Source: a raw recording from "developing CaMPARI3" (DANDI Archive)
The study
CaMPARI is a fluorescent calcium sensor that violet light converts permanently from green to red while calcium is high. Its fluorescence also dims reversibly on binding calcium, the opposite sign to GCaMP. The authors expressed CaMPARI1 and candidate variants in mice with viral vectors and compared them by two-photon imaging of visual cortex.

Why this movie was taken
It is one of many recordings made for that comparison, here CaMPARI1 from a local AAV injection. Living mouse (C5, P60), primary visual cortex, 200 µm deep by the recording's name, excitation 950 nm. Left: fluorescence, where active neurons should darken. Right: same area, fall below each pixel's 85th percentile in noise units (1 black, 10 white), so a calcium rise should appear white. 150 frames cover 0 to 39.73 s, about 0.27 s apart, each averaging 8 raw frames (30 Hz), with smoothing in time and space. The excerpt was placed using the authors' traces, so it is not a random sample. Stimuli, and timing relative to any photoconversion, are not stated. No motion or bleaching correction; flickering mottle is noise, and movement, bleaching, stray light or vessel shadows can also show. Scale not recorded; orientation may be rotated or mirrored.

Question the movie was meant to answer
Does CaMPARI1 fluorescence change locally over time in this field, and if so where, when and for how long?

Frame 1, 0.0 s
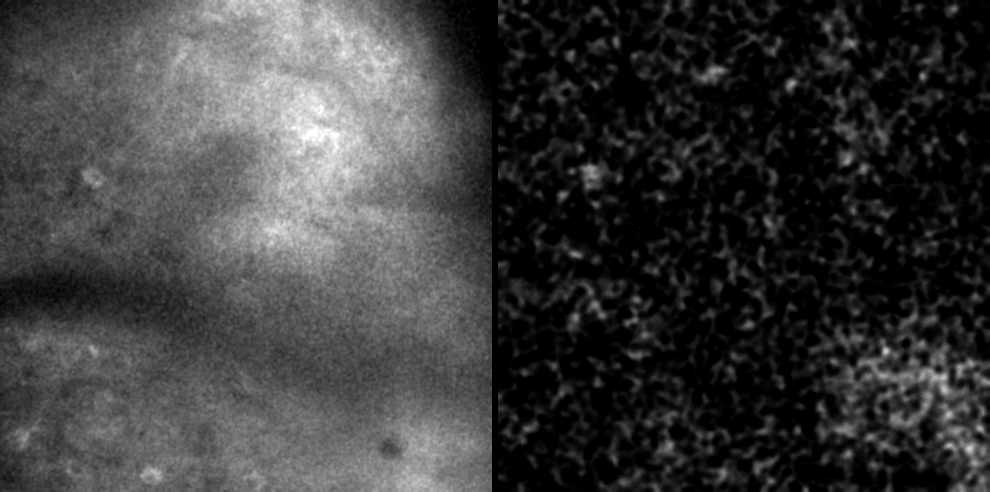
These are neurons of mouse primary visual cortex, probably layer 2/3 given the nominal 200 µm depth, making CaMPARI1 after a local AAV injection. Spikes open voltage-gated calcium channels, and the calcium that enters binds the sensor and reversibly dims its green form until pumps and exchangers clear it. The experiment asks whether such dimming can be seen in single cell bodies or in the neuropil, the felt of dendrites and axons between them.

Expression is uneven: neuropil gives a diffuse glow, strongest in one broad zone that may lie near the injection, and only a few small cell bodies stand out. Blood carries no sensor, so the dark band crossing the tissue is probably the shadow of an overlying vessel, and the small round dark spot could be a vessel in cross-section.

The tissue is not uniform at the start. A broad patch beside that spot, over the fainter far end of the vessel shadow, is already about 7% below its own high-fluorescence level. So is one isolated bright neuron on the opposite side of the field, by about 11% against 3% in the tissue around it. The patch is far larger than a soma, so a shared neuropil calcium rise is possible, but more blood overhead or a small tissue movement would look similar. The neuron's deficit is soma-sized and better suits calcium already high in one cell. Timing and recovery will help.

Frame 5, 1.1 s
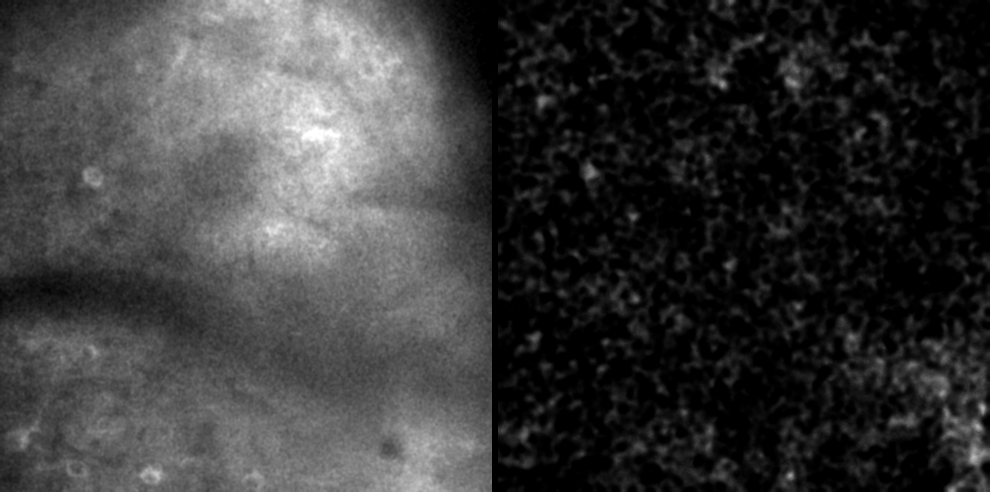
The broad patch of neuropil is regaining fluorescence. Its deficit falls from about 7% to 5% over the first second and draws back from the side nearer the tissue centre, leaving a weaker remnant at the far edge. Pumps and exchangers clearing calcium after shared activity could do this, but so could blood volume falling in the overlying vessel, because the patch lies along its shadow.

The isolated neuron recovers more slowly. Its whole soma is still about 8% down at 1.1 s, well below the tissue around it, as expected if residual calcium is still bound to CaMPARI1. The neuron near the field edge, a clear ring because the sensor largely spares the nucleus, is already back at its bright level.

Movement is not evident here: the cells keep their places to a small fraction of a soma width. Several rings look crisper than at 0 s mainly because the first frames of the excerpt are averaged less. A small depth shift is not excluded, but nothing in the cells requires one. Faint spots in the strongly expressing zone barely exceed noise.

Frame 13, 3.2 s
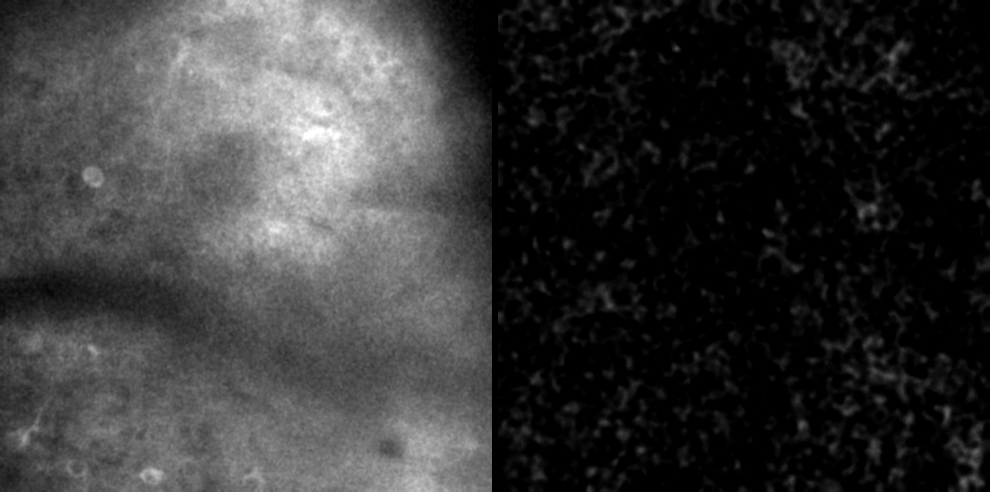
The isolated neuron holds a calcium-like deficit for longer than the rest of the field, then starts to recover. It stays about 7% dim from 1.6 to 2.7 s and brightens to about 5% by 3.2 s, while the edge neuron remains at its bright level. A deficit confined to one soma fits calcium leaving that cell, or CaMPARI1 releasing it slowly; bleaching is not the cause, since fluorescence is rising.

The neuropil is more than half recovered but not yet settled. The patch beside the vessel-like spot falls from about 5% to 2.5% below its bright level, with weak deficits left across much of the field. Calcium clearance in many dendrites and axons, or less blood absorbing light overhead, would both give this gradual course.

Within the strongly expressing zone, a small spot dims weakly from about 1.9 to 2.4 s and breaks up by 2.9 s. It has no cell outline and is no stronger than the noise elsewhere, so it is not evidence of a local calcium rise.

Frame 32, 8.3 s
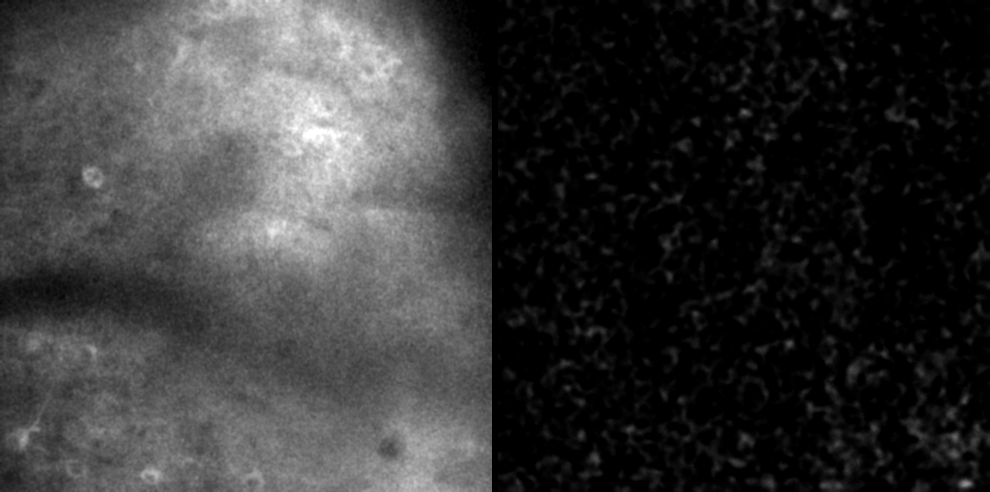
The tissue reaches its least calcium-dimmed state so far, and the isolated neuron recovers with it. Its soma returns to baseline by about 5.3 s and is brightest near 6.7 s, so its starting deficit lasted at least 5 s. Weak neuropil deficits thin from 3.2 to 4.8 s and almost vanish at 5.9 and 6.7 s. They begin returning at 7.5 s and are widespread by 8.3 s, slightly denser toward the far corner where the early remnant lay.

Synchronous network activity can load calcium into many dendrites and axons together, so a lull followed by a weak shared rise is possible. But the change spans weakly expressing tissue and the vessel shadow too, and amounts to only a few percent, which fits blood volume or illumination changing over the whole field at least as well. In mice expressing calcium-insensitive GFP, vessel changes alone alter two-photon fluorescence in this way [PMC12119086].

Both ring-shaped candidates, the isolated and the edge neuron, have started to dim by 8.3 s, only slightly more than the tissue around them, so neither yet shows activity of its own.

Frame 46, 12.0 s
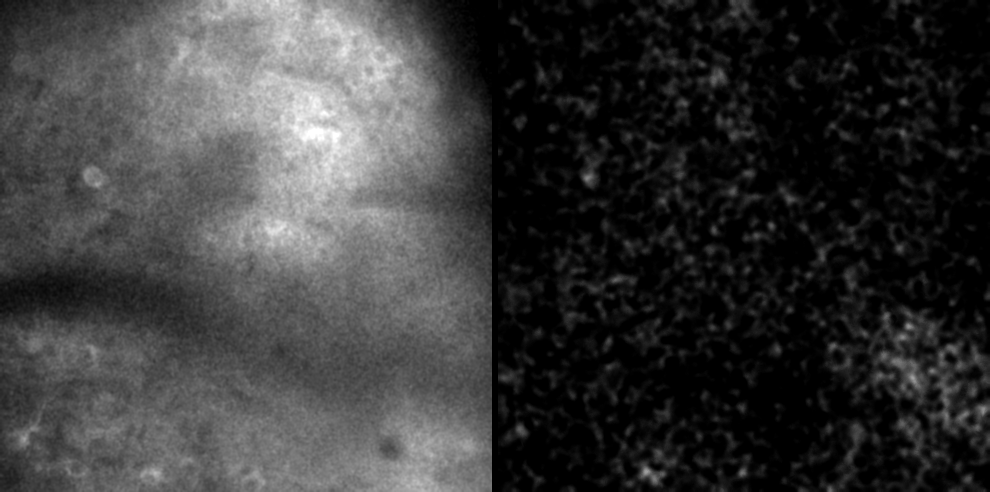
Two separate cell bodies dim together, the first pair of candidate somatic calcium rises. The ring-shaped neuron near the field edge parts from its surroundings at about 8.5 to 8.8 s, reaches about 9% at 10.7 s against about 3% in the tissue around it, and is fading by 12.0 s. That course suits a burst of spikes loading calcium, followed by clearance. The isolated neuron dims over the same seconds, to about 6% by 9.1 s and 8% at 10.7 s, and it stays there at 12.0 s. Similar onsets could mean shared input; the different recoveries suit separate cells.

Movement explains this poorly, because the cells do not shift sideways measurably and no neighbour brightens in exchange, though a small depth change cannot be excluded.

The neuropil beside the small vessel-like spot forms a broad deficit patch by 9.6 s that persists through 12.0 s, overlapping the region affected at the start. Tissue nearer the centre stays almost clear, so a uniform illumination change cannot explain it. The core of the vessel shadow, far across the field, dims with it, which points to more blood absorbing light overhead; shared dendritic and axonal calcium remains possible.

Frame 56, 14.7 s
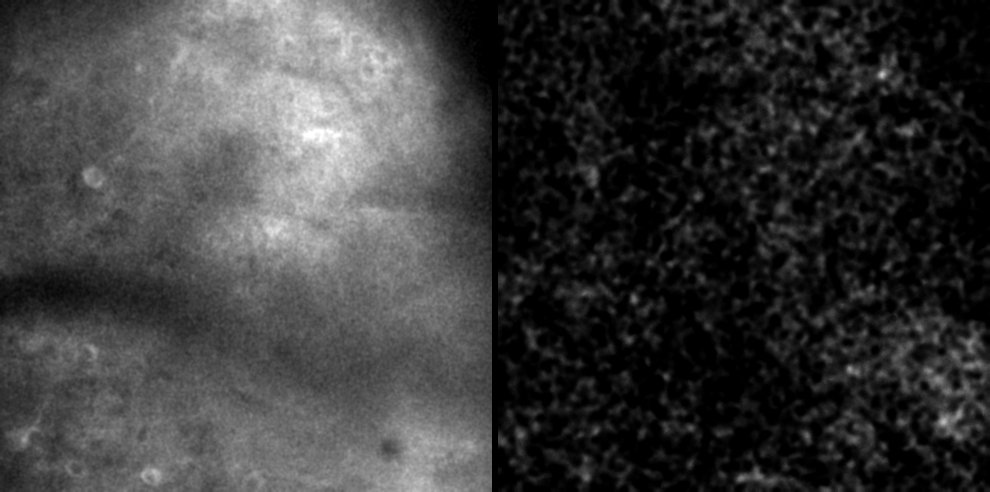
The neurons now separate: the edge cell recovers while the isolated one stays dim. Most of the edge neuron's deficit is gone by 12.8 s, and it is level with its surroundings by about 14.4 s, as expected once calcium is cleared; its episode lasted roughly 4 to 5 s. The isolated neuron remains about 6% down at 13.3 s and reaches about 8% at 14.7 s, which could be lasting low-rate firing. Different courses in two cells argue for independent somatic signals over one shared movement.

The neuropil beside the vessel-like spot partly recovers, from about 6% down at 12.3 s to 3% at 13.9 s, and then dims again to nearly 6% by 14.7 s, with weaker dimming spreading into the strongly expressing zone. The vessel shadow's core brightens and darkens in step with it, so changing absorption by overlying blood is the simpler reading; repeated calcium loading of dendrites and axons remains possible.

A ring-shaped neighbour further along the edge begins to dim from about 14.4 s, too weakly to call activity. A small new spot in the strongly expressing zone does not exceed noise.

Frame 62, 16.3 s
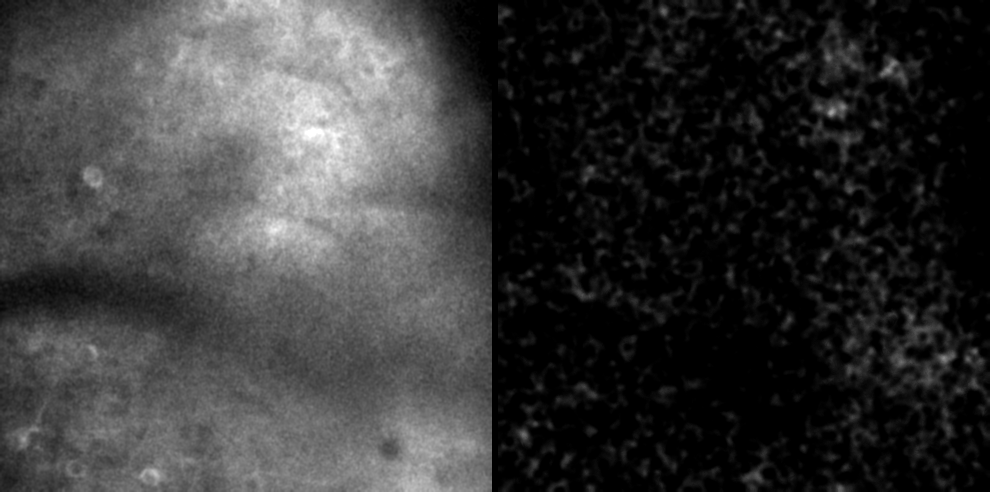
The neuropil beside the vessel-like spot dims a little further and then brightens quickly: its deficit is deepest at about 15.5 s, near 7%, is still strong at 16.0 s and falls sharply by 16.3 s. Recovery starts near the far corner, so what remains lies closer to the axis of the vessel shadow. The shadow's core darkens and recovers at the same time without widening or moving measurably, which favours changing absorption by blood overhead; calcium clearing from dendrites and axons could still contribute.

The isolated neuron gains slightly, from about 8% to 6% down, roughly as much as the tissue around it, so it has not clearly ended its own deficit. The edge neuron stays near baseline.

The ring-shaped neighbour along the edge is about 7% dim near 15.5 s and only a little brighter at 16.3 s. This could be a weak somatic calcium rise but is close to the noise for so small a cell. In the strongly expressing zone two small spots persist, neither matching a clear soma nor exceeding the fluctuations seen elsewhere.

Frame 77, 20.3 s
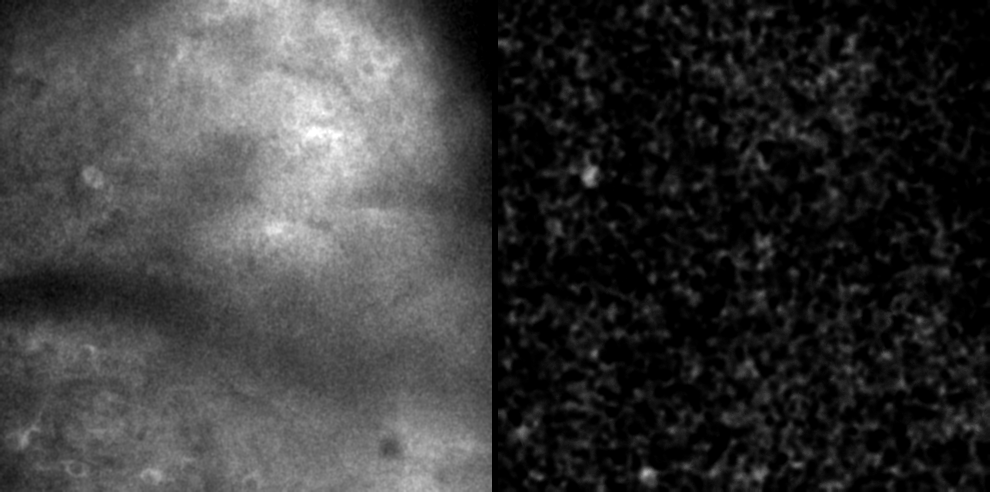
Two separated neuronal cell bodies dim together late in this interval, as they did about 11 s earlier. The isolated and the edge neuron leave their plateaus at about 19 s and are about 11% and 7% down by 20.3 s, against roughly 3% in the tissue around them. Spiking in both cells could load enough calcium to dim CaMPARI1, and the shared onset could mean common input. Recovery is not yet visible.

A shared cause other than calcium remains possible, since weak deficits spread through the neuropil from 18.9 s and the cell with a process also fades by about 5%. But the two bright somata fall further than their surroundings, they do not shift sideways measurably, and no other cell brightens, so movement alone is a poor fit.

Before this, the neuropil patch beside the vessel-like spot is almost clear by 17.1 s and then weakly dims again, to 3 to 4% by 20.3 s. The faint cluster of deficits in the strongly expressing zone is lost by 18.1 s and never rose clearly above noise.

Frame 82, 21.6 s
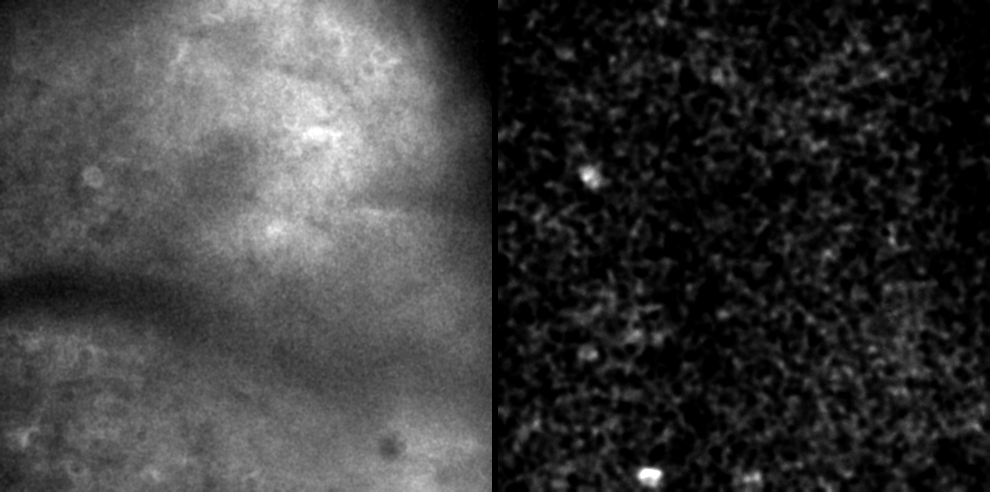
The edge neuron dims further, to about 14%, catching up with the isolated neuron, which reaches a plateau of about 14% from 20.8 s and holds it through 21.6 s. Continued spiking, loading calcium faster than pumps clear it, could keep CaMPARI1 dim in both; neither cell has recovered after more than 2 s.

Both deficits are confined to the somata, with only 3 to 4% dimming around them. A third ring-like cell just beyond the vessel shadow joins in, about 9% down by 21.3 s, and stands out as a soma-sized deficit. The edge neuron's ring-shaped neighbour fades by about 8%, less distinctly. Several cells dimming together fits shared drive to the local network. A depth change in that corner would also lower contrast in several cells, but it should bring other structures into view, and none brightens.

A weak neuropil patch re-forms beside the vessel-like spot, toward the centre, with streaks along the border of the vessel shadow. These have no cell outline and fit changing blood absorption at least as well as local calcium.

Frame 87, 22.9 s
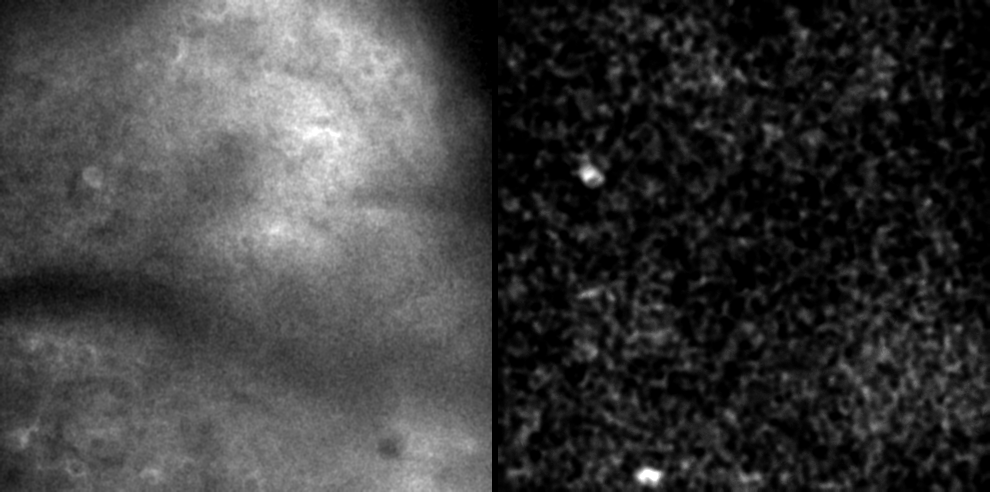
Two neuronal cell bodies stay dim for more than 3 s after onset, which would fit continued spiking, or calcium slow to clear and leave CaMPARI1. The edge neuron's deficit barely changes, at 13 to 14%. The isolated neuron's weakens slightly around 22.1 to 22.4 s, then strengthens again by 22.9 s, densest on one side of the soma; noise is enough to give that asymmetry.

The ring-like cell just beyond the vessel shadow also stays about 9% dim and is only starting to stand out less. Its time course follows the edge neuron's, so both may be receiving the same drive. The outlines of all three cells stay in place.

The neuropil near the vessel-like spot settles into a broad deficit of about 6%, in much the same region as before, and the core of the vessel shadow darkens alongside it by a similar fraction. This recurrence without a cell outline, in two places along one vessel's path, fits absorption by overlying blood better than calcium in two separate stretches of dendrites and axons, although neuropil activity could drive the blood change.

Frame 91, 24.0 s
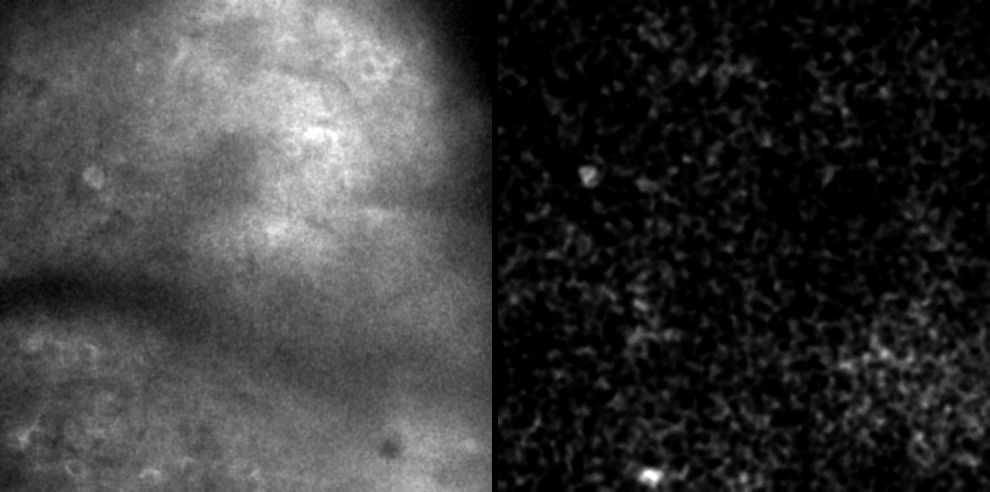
The somata begin to recover in sequence. The isolated neuron brightens steadily from about 23.2 s, from 13% to 10% down by 24.0 s, as expected if firing slows and calcium is pumped out. The ring-like cell beyond the vessel shadow recovers faster, from 9% to about 5%. The edge neuron stays deeply dim, still near 12% at 24.0 s, almost 5 s after onset. Different departures suit independent cells and weaken a single shared movement as the whole explanation.

The strongly expressing zone brightens by about a percent over this second, so a small shared gain in light may add to the recoveries, but it is too small to account for them.

The neuropil patch by the vessel-like spot does not follow. It holds at about 6% down, densest toward the tissue centre, while the vessel shadow's core also stays dark and small deficits gather along it. Patch and shadow staying together while other tissue brightens fits blood still absorbing light along that vessel at least as well as local dendritic and axonal calcium.

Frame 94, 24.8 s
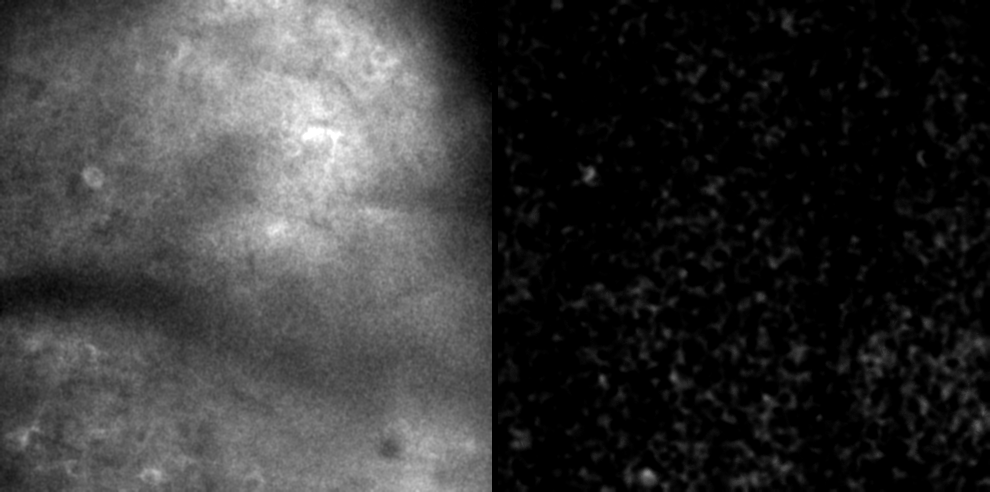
The edge neuron now recovers quickly: its deficit falls from about 12% to 6% between 24.0 and 24.8 s, more than 5 s after onset. If spiking loaded the calcium, the cell is probably firing less, so pumps and exchangers can clear the ion and CaMPARI1 brightens again. The isolated neuron, which started earlier but rises more gradually, reaches about the same level, 6 to 7% down, at 24.8 s. The two cells therefore differ in the shape of their recovery, with little lag left between them.

The neuropil brightens too. The patch beside the vessel-like spot loses its densest inner part and leaves a weak remnant toward the far edge, while faint deficits thin across most of the field. This points to a shared change in light, such as less blood overhead, or to network activity ending everywhere at once. Both somata recover by more than their surroundings, so uniform brightening cannot explain them, and their outlines stay in place as they brighten.

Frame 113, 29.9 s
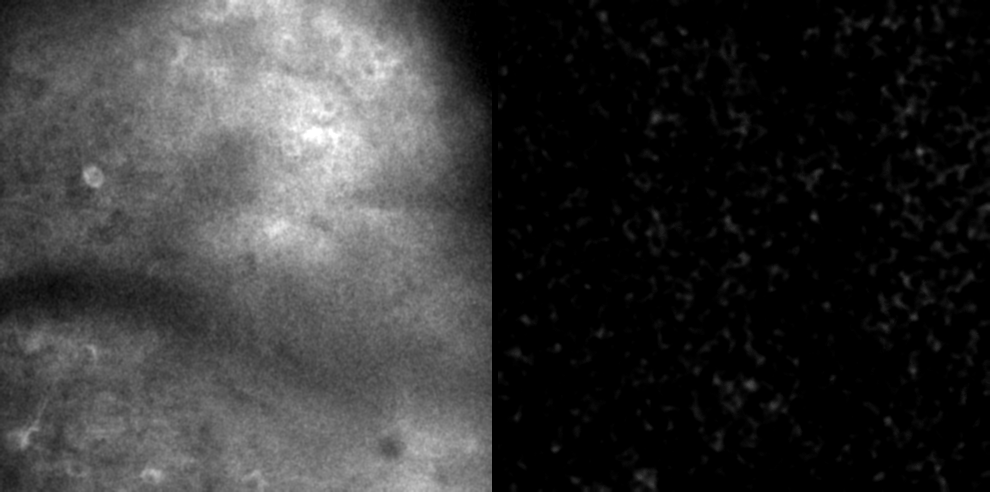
Both candidate neurons finish recovering, and the tissue settles for several seconds into its calcium-poor, bright state. The edge neuron's deficit is slight at 25.6 s and gone by 26.4 s, so its dimming lasted about 7 s; the isolated neuron's remnant fades by about 27 s, and the soma goes on brightening slowly to 29.9 s. Pumps and exchangers clearing calcium after firing slows would produce this. The slow tail in one cell may reflect residual calcium or slow release by CaMPARI1, which unbinds calcium more slowly than its successor CaMPARI2 [PMC6202339].

The neuropil beside the vessel-like spot brightens fastest, losing its deficit between 24.8 and 25.6 s, together with the core of the vessel shadow and most of the field, which favours a shared light or blood-volume change. This near-complete return late in the excerpt also argues against strong bleaching.

By 29.9 s weak deficits return, mainly in the strongly expressing zone and at the adjacent far edge, leaving that patch clear. A faint deficit of about 4% flickers at the edge neuron from 28.3 s, too weak to call renewed calcium activity.

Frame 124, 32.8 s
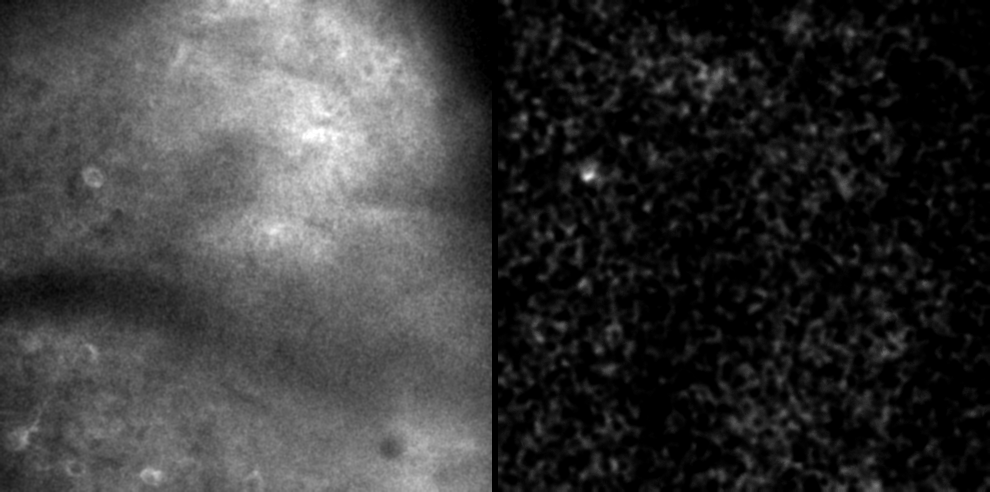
The isolated neuron dims again, and this time without the edge neuron, which makes it a better candidate for calcium entry of its own. It starts at about 32.0 s, roughly 13 s after its previous onset, and falls steeply to about 11% below its bright level by 32.8 s, against 2 to 3% in the tissue around it. A spike burst could load calcium this quickly. Its ring and dark nucleus remain visible while the soma fades, and its outline does not shift. The edge neuron stays bright, its faint flicker having faded by about 31 s.

Weak deficits spread through the neuropil from about 31.5 s, in both the strongly expressing zone and the tissue short of the vessel-like spot. Such a broad change fits shared light or blood-volume change at least as well as network activity, and a small depth shift is not excluded. The soma exceeds it several-fold, but its recovery is not yet seen.

